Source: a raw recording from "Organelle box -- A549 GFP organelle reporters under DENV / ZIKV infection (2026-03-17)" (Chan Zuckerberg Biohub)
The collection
Live A549 human lung adenocarcinoma cells, each well carrying one GFP-tagged organelle marker, were imaged in 3D on a spinning-disk confocal every 6 h, either uninfected or given dengue or Zika virus. Each field pairs GFP with label-free phase reconstructed from brightfield; machine-predicted nucleus and membrane channels exist but are not shown.

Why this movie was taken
It is one of 9 Zika fields with this marker, all from well D2; dengue (well C2) and uninfected (well A2) fields were filmed for comparison. It was not chosen for what it shows and may be uneventful. Left: GFP-tagged H2BC21, a chromatin marker, as a maximum projection that may not span the whole cell depth, gamma 0.7, brightest parts may saturate. Right: phase, one plane. 0.353 µm per pixel. Four frames, at 0, 6, 12 and 18 h after the first; later frames had no cells in focus and were cut. Filming began a few hours after virus was added; exact delay and dose are not given. No channel reports which cells are infected. Cells can move, divide or detach unseen between frames. Bleaching, drift and focus are uncorrected; fields of one well may overlap and are not independent replicates.

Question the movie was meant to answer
Do chromatin, nuclear shape, cell number or cell appearance change over 18 h in a Zika-exposed well, and if so, how?

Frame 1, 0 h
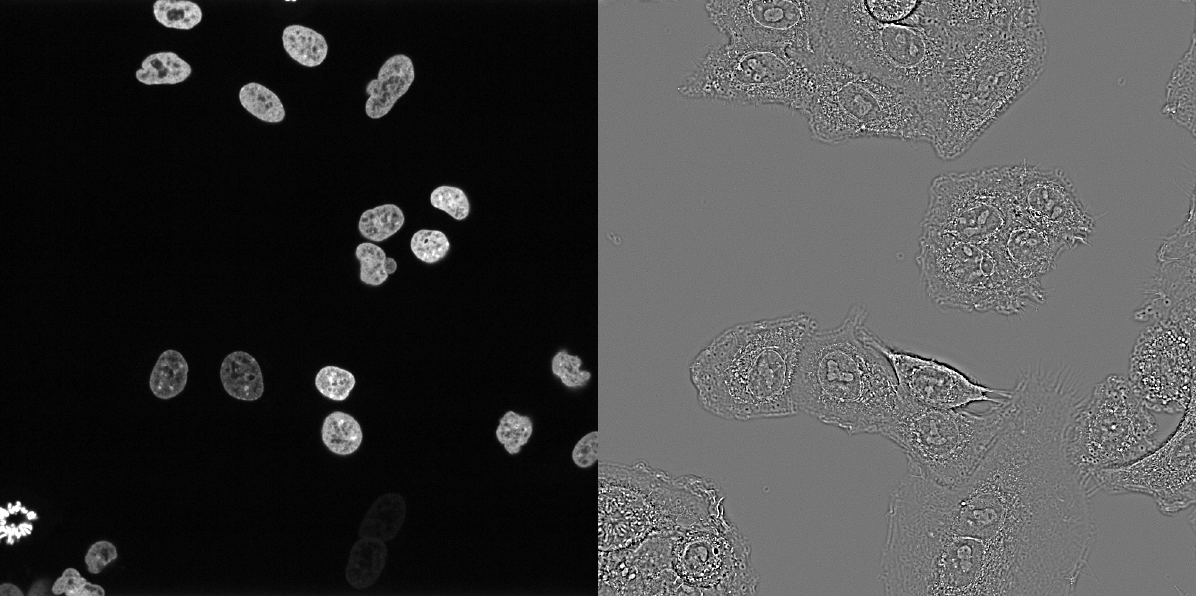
These A549 lung epithelial cells carry GFP on histone H2B, which is built into nucleosomes, so the signal maps DNA packing: brighter foci are denser chromatin, and the dark holes are mostly nucleoli, which phase shows as dense bodies inside the nuclei. Zika virus is an RNA virus known to replicate on ER membranes in the cytoplasm, so any change in chromatin would probably be indirect, through stress, cell-cycle disturbance or death. Nothing here identifies infected cells.

A few hours into exposure, the population looks alive and proliferating. Cells sit in flat, well-spread islands with thin lamellar edges and granular cytoplasm, and most nuclei are smooth ovals with open, textured interphase chromatin. One cell at the lower left has condensed its chromosomes into a very bright ring, consistent with a prometaphase or metaphase rosette seen along the spindle axis. A rounded cell at the top edge, with a sliver of intense H2B signal, may also be in mitosis.

Several nuclei are already lobed or notched, and one carries a small chromatin-containing bud or adjacent micronucleus. Such defects are common in aneuploid cancer lines, so they are a baseline, not evidence of infection. The faint pair of nuclei in one broadly spread region, perhaps a binucleate cell, probably reflects low tagged-histone expression, since their phase structure looks intact.

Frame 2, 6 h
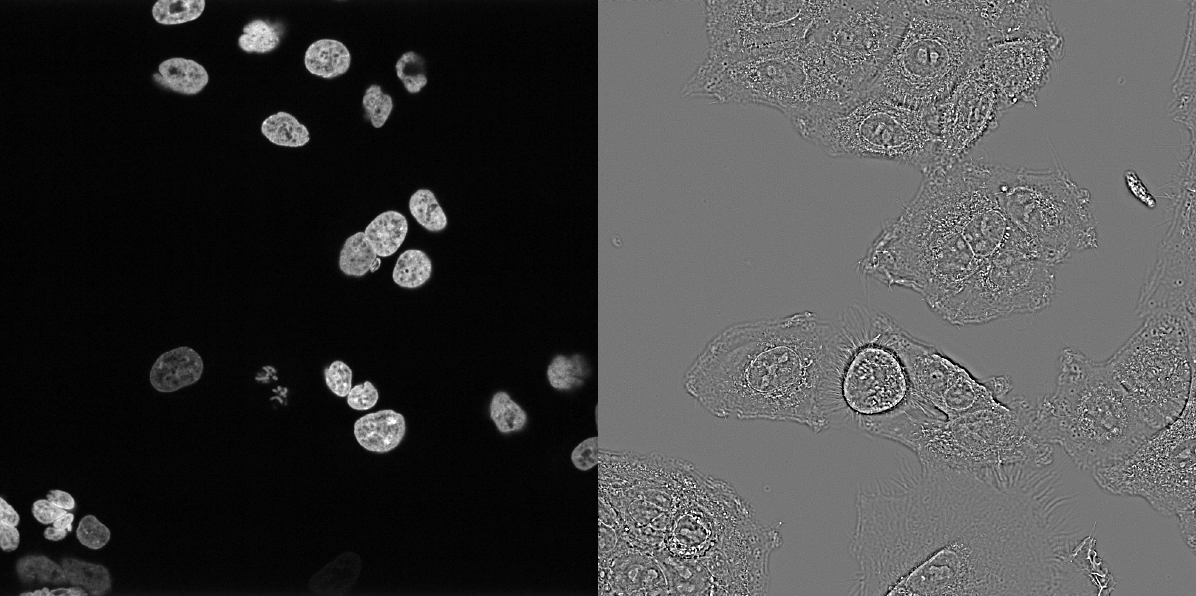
The population is still cycling 6 h later. A previously flat, weakly labelled cell in the lower-central island has rounded up, leaving retraction fibres on the substrate, and its chromosomes are now separate rods in two loose groups. This could be prometaphase or early anaphase, because the projection may miss part of so tall a cell. Beside it, one bright nucleus has been replaced by two smaller, touching ones, most simply daughters of an unseen division. The large lobed nucleus in the upper island has likewise given way to two smaller nuclei in two compact cells, one of them hollowed by a dark cavity. The rounded cell at the top edge is gone, and a bright nucleus just inside that edge may be one of its daughters.

The ring-stage cell has probably left mitosis abnormally. Two groups of bright chromatin now flank its former place, one partly outside the field; the fully visible group is split into about four unequal lobes instead of one oval nucleus. Edge crowding keeps the link uncertain, but chromosomes reassembling as separate clumps would give this shape.

The small chromatin body beside the notched nucleus has shrunk from a smooth sphere to a crumpled remnant, suggesting micronuclear collapse, though its membrane is not labelled. The main nucleus is now smoother. Interphase chromatin otherwise remains open, with no widespread condensation or cell loss, so there is no clear Zika effect yet.

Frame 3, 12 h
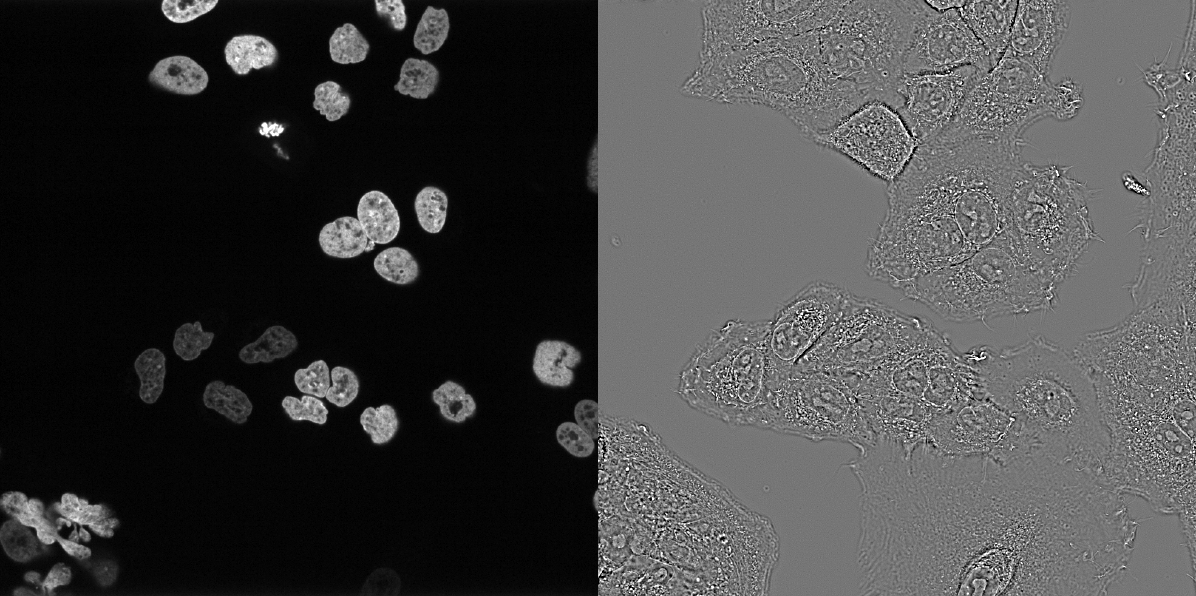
The population kept dividing, while nuclear shape became less regular. In the lower-central island, five nuclei or mitotic figures have become eight nuclei. Four weakly labelled nuclei, each with about half the H2B signal of the two weak nuclei at the start, now lie where the rounded mitotic cell and its weak neighbour were, so both have most likely divided. The large bright nucleus probably divided too, since two smaller nuclei nearby together carry about its signal. In the upper island, a smooth oval nucleus has apparently been replaced by two smaller, crinkled ones, and another cell has contracted and condensed its chromosomes into a bright clump with a fainter separate strand, either unaligned chromosomes or a second group only partly captured.

The crinkled outlines therefore occur mainly where divisions seem recent, as expected of nuclei still re-expanding. The two multilobed groups at the lower left, which appeared beside the earlier ring-stage mitosis, are now stretched and twisted, with small lobes joined by thin chromatin strands; phase shows no apoptotic blebbing there. Faulty chromosome segregation could explain this. A viral contribution is possible, because in Zika-infected A549 cells replication vesicles come to cluster on one side of the nucleus (PMC13288479), but whether they dent nuclei here is a guess. By contrast, the central group's nuclei have stayed mostly smooth, two of them have enlarged to just over 200 µm², and the collapsed chromatin remnant persists.

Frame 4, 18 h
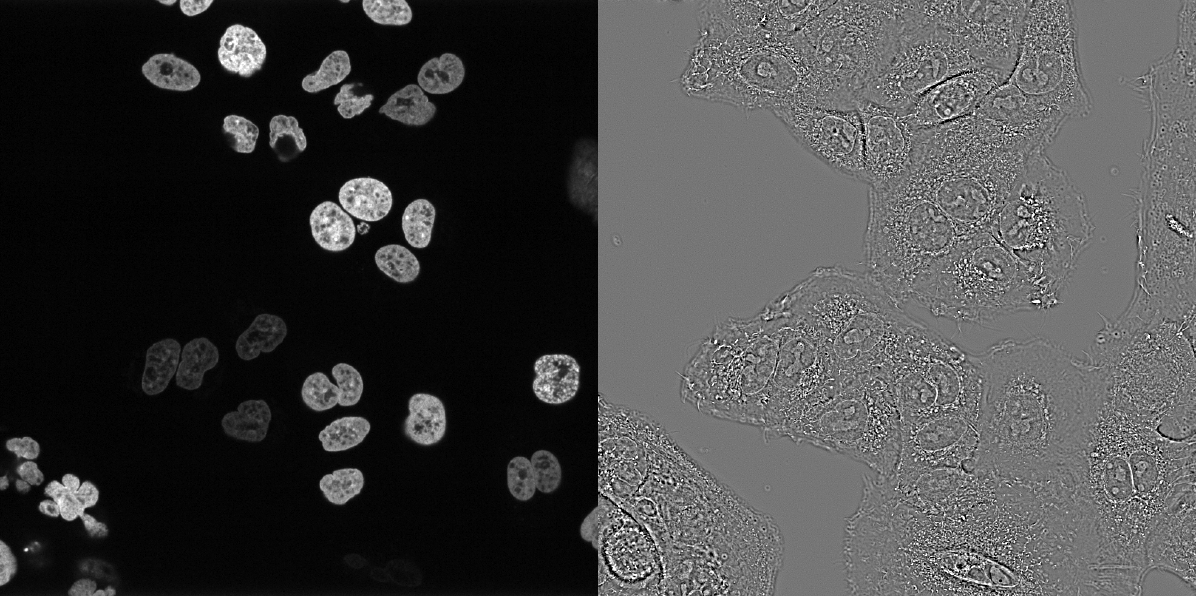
The upper-island mitosis has finished: where its condensed chromosomes lay, two small nuclei now sit in neighbouring compact cells. One is a crescent around a dark cavity, probably indented by something in the cytoplasm. One of the crinkled young nuclei in that island has become ragged and deeply bitten, in a cell that looks compact in phase.

In the lower-central island, nuclear number is unchanged and most crinkled nuclei have smoothed and several have enlarged, supporting recent mitotic exit over lasting damage. The notched nucleus at the right has condensed its previously fine chromatin into coarse bright grains while keeping nucleolar voids. Prophase is the best reading: the nucleus has roughly doubled in area and H2B signal since the first frame, as after DNA replication, and in other fields, one of them uninfected, nuclei of this texture gave way to two nuclei within 6 h.

The lower-left cells have diverged further, with a flower-like multilobed nucleus and separate chromatin bodies. Because much of their cytoplasm remains spread, faulty mitosis with micronucleation seems likelier than widespread apoptosis. Beside them a cell has rounded up around only a few faint chromatin flecks and one intense point, either a mitosis mostly outside the projection or a dying cell. The faintly labelled spread cell at the bottom now shows three small, unequal chromatin bodies, so its nuclei may also have broken up.

Zika could contribute, but notched, cavity-bearing and multilobed nuclei also occur in uninfected fields of this series, and the central nuclei here stay smooth. Nuclear shape alone therefore does not reveal infection.

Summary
H2B-GFP reports chromatin packing in these A549 cells as they condense, segregate and repackage chromosomes, while phase shows their spreading and rounding. Zika virus is known to replicate on ER membranes in the cytoplasm, so nuclear effects would probably be indirect.

At 0 h most nuclei were smooth, open interphase ovals, but one cell was in mitosis and several nuclei were already lobed. By 6 h a weakly labelled cell had rounded into mitosis, paired smaller nuclei suggested other divisions, and multilobed chromatin groups flanked the site of the first mitosis. By 12 h nuclei in the lower-central island had increased from five, counting that mitotic figure, to eight. Many were crinkled, another upper-island nucleus had apparently divided, and a further cell there had condensed its chromosomes. By 18 h that cell had apparently produced two daughters, and most crinkled lower-central nuclei had smoothed, as expected when nuclei expand after mitosis. The four central-island nuclei never visibly divided and ended smooth; two of them roughly doubled their H2B signal, so they were probably progressing through S or G2. The lower-left groups stayed multilobed and gained separate chromatin bodies.

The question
This movie and its controls answer the question partly: nuclei changed, but mostly in ways uninfected cells also show. Detected nuclei rose from 20 to 33 over 18 h, against 25 to 45 in an uninfected field; cell movement affects both counts. Chromatin changed mainly with mitosis. The coarse nucleus at the right at 18 h was most likely in prophase, since an overlapping field filmed 6 h longer shows two nuclei in its place. Irregular outlines rose from 3 of 16 whole nuclei to 9 of 27; two uninfected fields gave 7 of 40 and 14 of 38 at 18 h, so this field lies within their range. Lower-central nuclei smoothed by 18 h, while upper-island and lower-left ones became more distorted. Most cells stayed spread, with no widespread cytopathic change. In other A549 cultures given a high Zika dose, impedance, a measure of cell attachment and shape, begins to fall at about 24 h after infection (PMC9431523), so this movie may simply end too early. Without infection labels, with one well per condition and one small field sampled every 6 h, a Zika effect is neither shown nor excluded.

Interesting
1. Possible faulty mitoses. The 0 h ring-stage cell was followed by multilobed nuclei joined by strands, and two bright lower-central nuclei, probably the 6 h pair, remain touching to 18 h and seem to share one cell outline. The right-hand pair is different: the overlapping field shows both nuclei, apparently in one cell, from 0 h. Low to moderate confidence, since the ring cell sat at the edge and a thin boundary could be missed. Zika can cause multipolar spindles in HeLa cells (PMC5303270), but an uninfected field here also holds bright, multilobed nuclei with small satellites. A membrane label and 5–10 min imaging, with infected and uninfected wells, would test it.

2. Cavity-bearing nuclei. One upper-island nucleus is hollowed at 6 h, and a crescent nucleus at 18 h lies where a mitosis was seen at 12 h. Nuclei may reassemble around a centrosome, or a viral ER compartment may press inward. These can coincide, because Zika compartments form around the centrosome (PMC13517270). An uninfected field contains a similar crescent, so no virus is needed. Staining for double-stranded RNA, ER, centrosomes and lamin would show which hollows contain viral membranes.

3. Diluted label. Two weakly labelled nuclei apparently became four by 12 h, each with about half the parental H2B signal, and their total did not rise (about 67 units at 0 h, 65 at 12 h, 58 at 18 h). Meanwhile two central nuclei roughly doubled theirs. The weak daughters may therefore carry inherited histone with little new synthesis, so their similar dimness does not show stable expression. Moderate confidence, since the projection may miss depth. Following sorted dim cells for several divisions would test it.

